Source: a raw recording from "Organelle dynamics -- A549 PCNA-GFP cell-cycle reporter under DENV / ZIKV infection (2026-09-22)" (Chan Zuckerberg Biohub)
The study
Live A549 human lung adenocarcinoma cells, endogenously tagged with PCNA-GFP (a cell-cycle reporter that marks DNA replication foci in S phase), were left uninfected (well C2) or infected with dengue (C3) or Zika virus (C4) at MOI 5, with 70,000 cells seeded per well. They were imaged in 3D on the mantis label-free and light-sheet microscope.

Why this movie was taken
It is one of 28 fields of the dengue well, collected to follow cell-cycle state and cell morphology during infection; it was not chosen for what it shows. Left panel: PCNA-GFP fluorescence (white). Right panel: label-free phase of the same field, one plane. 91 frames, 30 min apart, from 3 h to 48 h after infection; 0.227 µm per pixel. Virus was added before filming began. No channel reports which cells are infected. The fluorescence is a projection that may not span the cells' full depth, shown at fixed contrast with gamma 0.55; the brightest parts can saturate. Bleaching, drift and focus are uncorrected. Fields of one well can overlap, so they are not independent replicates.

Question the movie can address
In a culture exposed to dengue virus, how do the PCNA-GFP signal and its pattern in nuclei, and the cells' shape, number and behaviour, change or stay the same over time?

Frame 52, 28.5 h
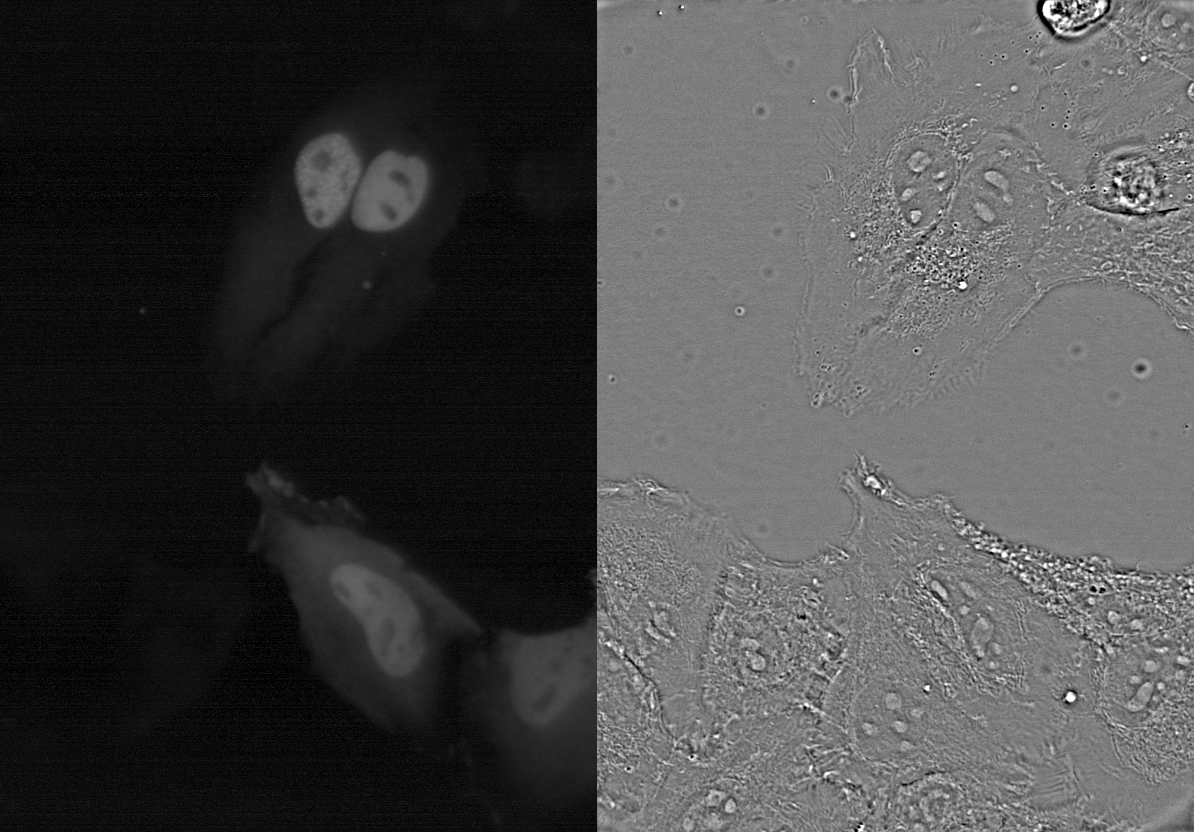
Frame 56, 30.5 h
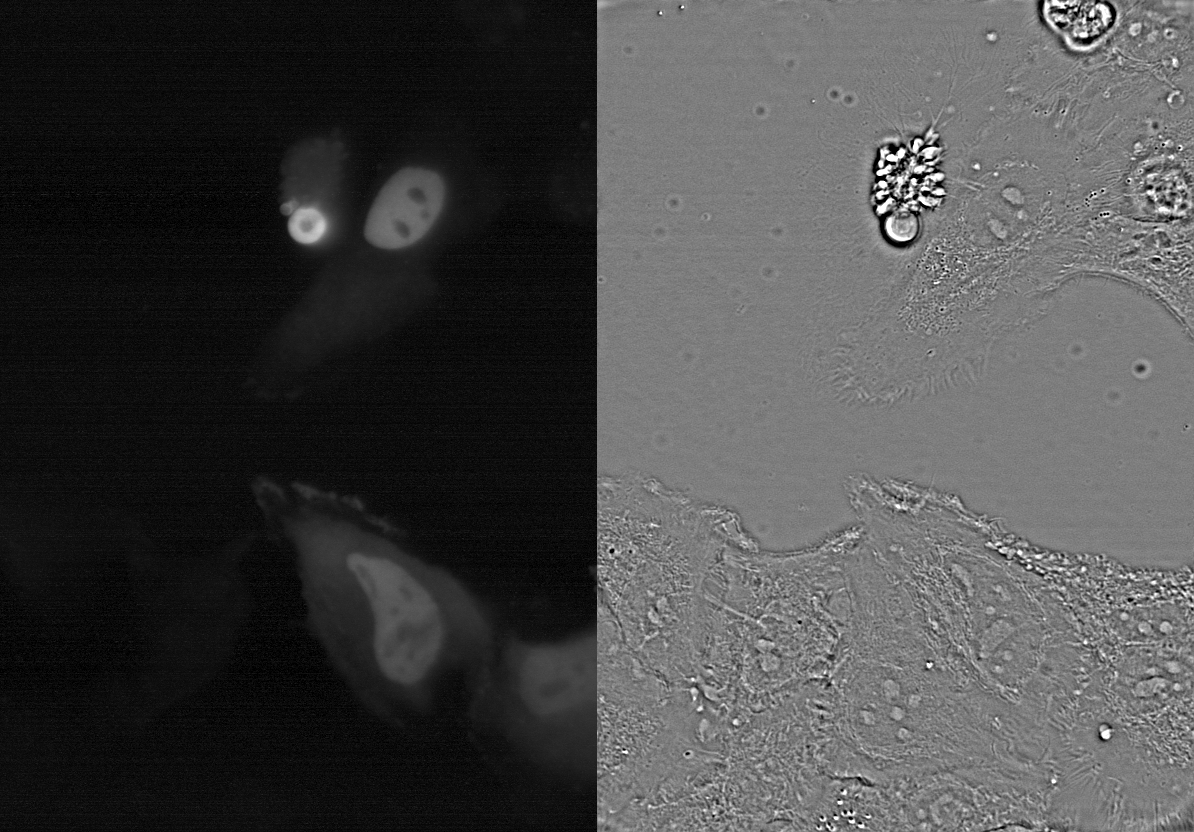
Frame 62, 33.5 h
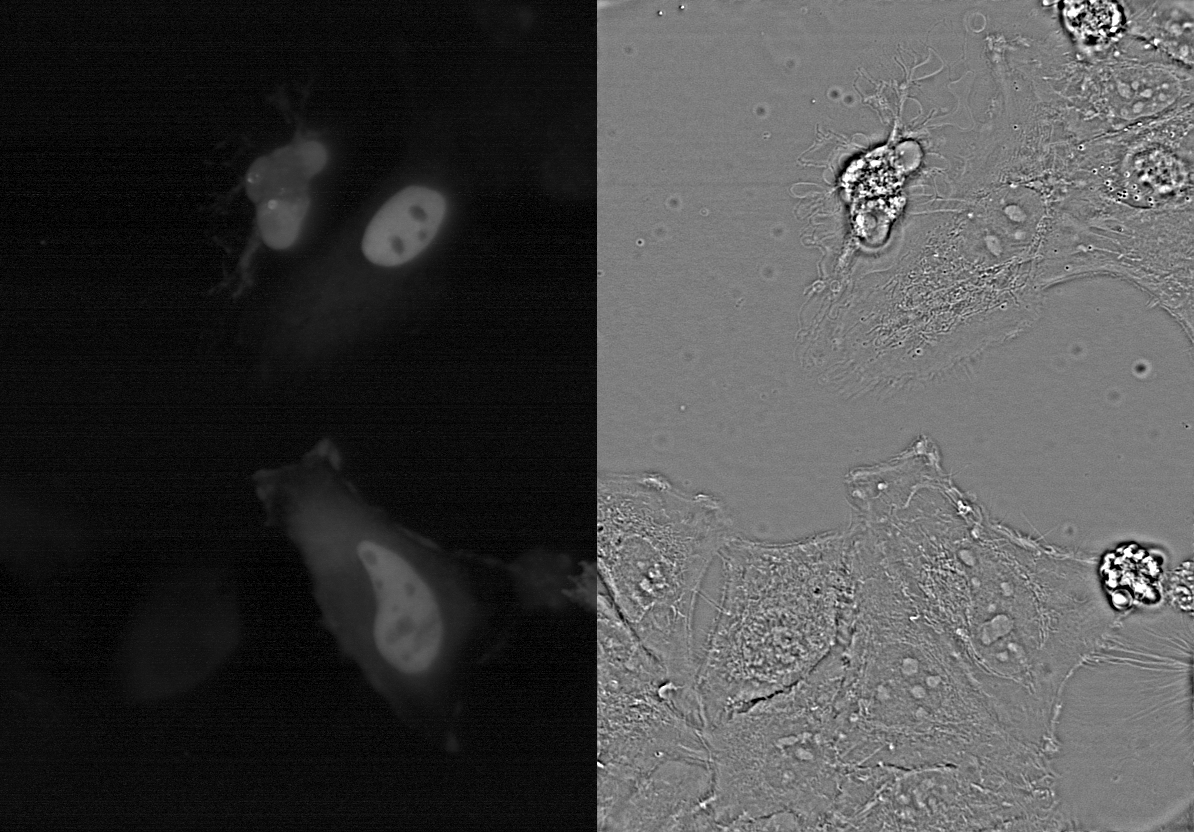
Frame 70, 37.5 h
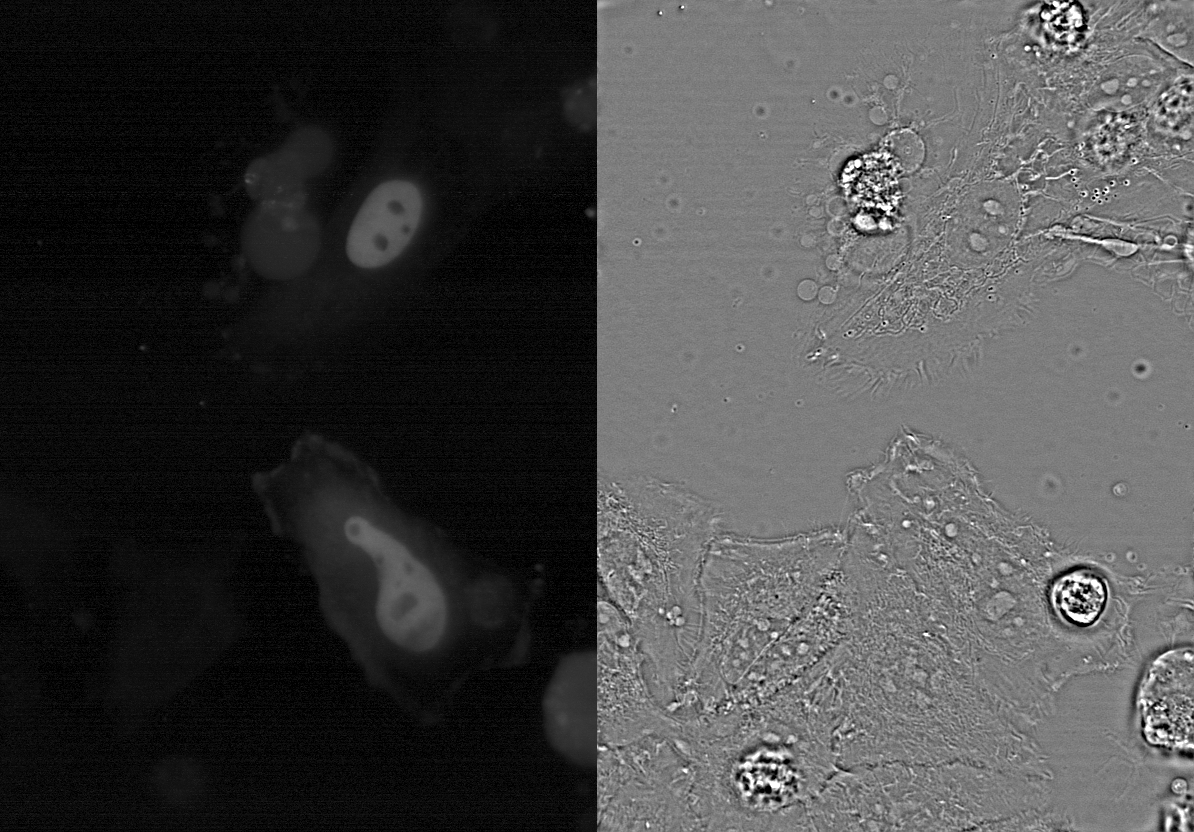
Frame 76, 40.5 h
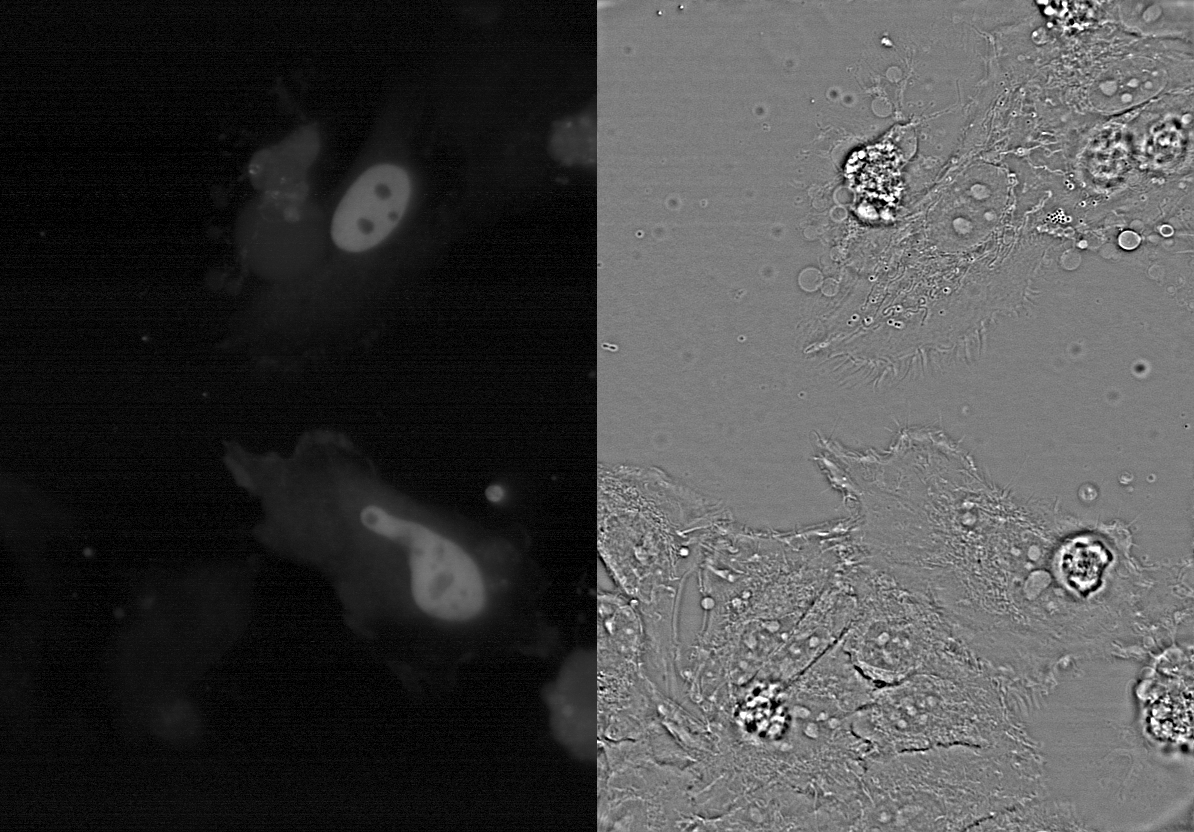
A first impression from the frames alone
A nuclear arm holding a nucleolus extends for hours, then recoils with its contents. Seen: the nucleus tapers around a PCNA-dark nucleolar gap from 28.5 h and forms a rounded knob on a neck at 35-43 h. At 44.0 h the arm is a thin beaded thread, at 44.5 h a hook with an elongated dark slit, and by 45-48 h a blunt taper with a round gap at its tip. PCNA stays nuclear. Inference: the nucleolus was probably deformed and pulled back through the neck when tension fell as the cell changed polarity. The mother's nucleus was also lobed, so a soft or uneven lamina may recur after mitosis.

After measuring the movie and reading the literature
A shrinking nuclear arm briefly stretches its nucleolus
In one cell of a dengue-exposed culture, a narrow arm of the nucleus with what is very probably a nucleolus at its tip shortened within about an hour, and that body was drawn out to nearly three times its width before rounding up again inside the nucleus.

The cause of this event could not be tested: no force, adhesion, lamin or nucleolar marker exists, and frames are 30 minutes apart. What follows is one event in one cell; none was found in five other movies inspected at intervals.

A daughter cell born at about 25.5 h carries a small dark body, very probably a nucleolus, near one pole of its nucleus. That pole becomes a narrow arm with the body in its rounded tip. Phase shows a dense body at the same place.

The first reader's sequence is right, but 'extends for hours' is not. From 37.5 to 43.5 h the tip stays 24-26 µm from the body centre, while the neck narrows from 5.6 to 3.9 µm. The pole thinned and bent more than it lengthened.

Between 43.5 and 45 h the arm shortens. In one half hour the tip moves 7.0 µm and the body 2.7 µm. The nucleolus, with aspect ratio 1.05-1.37 in 19 of 19 frames before, reads 2.8, 2.0, 1.25 and 1.1 in the next four. Two other nucleoli in the same nucleus do not stretch. That control, and agreement in phase, argue against projection, tilt or blur as the whole cause, though blur could exaggerate the 44.0 h thread. No PCNA leak is visible.

A lagging pole retrieved as the cell shifted is the likeliest account (about 55%). Several measurements weaken 'tension fell': the distance did not grow under supposed pulling; the tip was not fixed after 40.5 h; a dead cell came within about 10 µm of it as the neck thinned most; and the pole stayed tapered to the end. Shaping by moving cell edges fits nearly as well. A recurring soft lamina is not supported, since the sister nucleus looked smooth at 26-27.5 h. Nucleoli were also elongated at about 27.5-31 h, and a waisted nucleus in another dengue field kept an elongated gap without recoil, so elongation alone is not special.

Nothing ties this to dengue: lobed or waisted nuclei appear in five of five other movies, two of them uninfected.

Nucleoli elongating in nuclei forced through 2 µm gaps are published (PMC11574006), and so is nuclear recoil after pores (PMC6627020). What remains new is a single case in open culture, during retraction. Minute-scale 3D imaging with lamin, actin and nucleolar markers, plus cutting the cell edge beyond such an arm, would decide between recoil, edge-driven shaping and a push by the dead cell.

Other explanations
1. DEAD CELL PUSHING OR DRAGGING the arm (about 20%, may contribute). For: its centre is within about 10-17 µm of the tip at 41.5-44.5 h, when the neck thins and recoils (rough automatic positions). Against: the narrow arm existed at 37.5-40.5 h, when it was 32-38 µm away.
2. VISCOUS SHAPING BY MOVING CELL EDGES, no stored tension (about 15%). For: edges reorganise at the same time, and PMC8730821 reports no relaxation after force removal. Against: the tip outran the body. Not separable from elastic recoil at 30 min.
3. PROJECTION, TILT OR MOTION BLUR (about 5%). Tilt could shorten the arm, and movement during the stack could exaggerate the 44.0 h thread. Against: two other nucleoli unstretched in the same frames, phase agrees, and 44.5 h still reads 2.0.
4. SEPARATE MICRONUCLEUS OR OVERLAPPING BODY (under 5%). The dark body ends inside the nucleus. The one near-break is 44.0 h, where a threshold of 62 disconnects the distal bead.
5. ANAPHASE BRIDGE (under 2%). The arm points away from the sister.
6. DENGUE EFFECT: cannot tell. One cell, no infection reporter; lobed nuclei occur in 2 of 2 uninfected movies.

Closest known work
PMC11574006 (opened, passages read) is nearest. NPM1-marked nucleoli in MDA-MB-231 cells protrude into 2 µm constrictions and elongate as the nucleus squeezes through; nuclear shape later relaxes. Same: a nucleolus elongates in a narrow nuclear segment. Different: built confinement and forward passage; here an open culture and an arm being resorbed.
PMC6627020 (opened, passages): HT1080 nuclei recoil and round after confining pores; link to rear detachment left open. No nucleolus in the passages read.
PMC8730821 (opened, passages): nuclei shaped viscously by moving cell boundaries. A rival mechanism.
PMC13761373 (opened, passages): nuclear blebs form within 12 h of mitosis and last hours, some reabsorbed. Small, plastic, rupture-prone.
PMC3206950 (opened, passages): interphase nuclear buds on chromatin stalks leading to micronuclei.
PMC6870954 (not in the open collection; unread): its title, on local boundary motion dilating intranuclear bodies, may be close.
LEFT AS NEW: one instance without built constrictions, during retraction of an arm. The search was ten queries of titles and abstracts.

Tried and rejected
Opening-based arm length jumped between frames; only area and major axis are used. Skeleton contours before frame 69 often leaked into cytoplasm; widths from them are not used, and tip positions at 34.5 h are approximate. The automatic arm survey found the main arm but gave many false hits, so its counts are not used. Cell-edge tracking in a check failed in several frames and is not used. Integrated PCNA rises through the event (15.5 to 17.7 units, frames 82-86), so it cannot serve as a leakage test. In field 0211 (dengue) a narrow-waisted nucleus holds an elongated dark gap for many hours without recoil: elongated nucleoli in narrow segments are not specific to retraction. In a check automatic control nucleoli before about 34 h and some large merged blobs are unreliable.

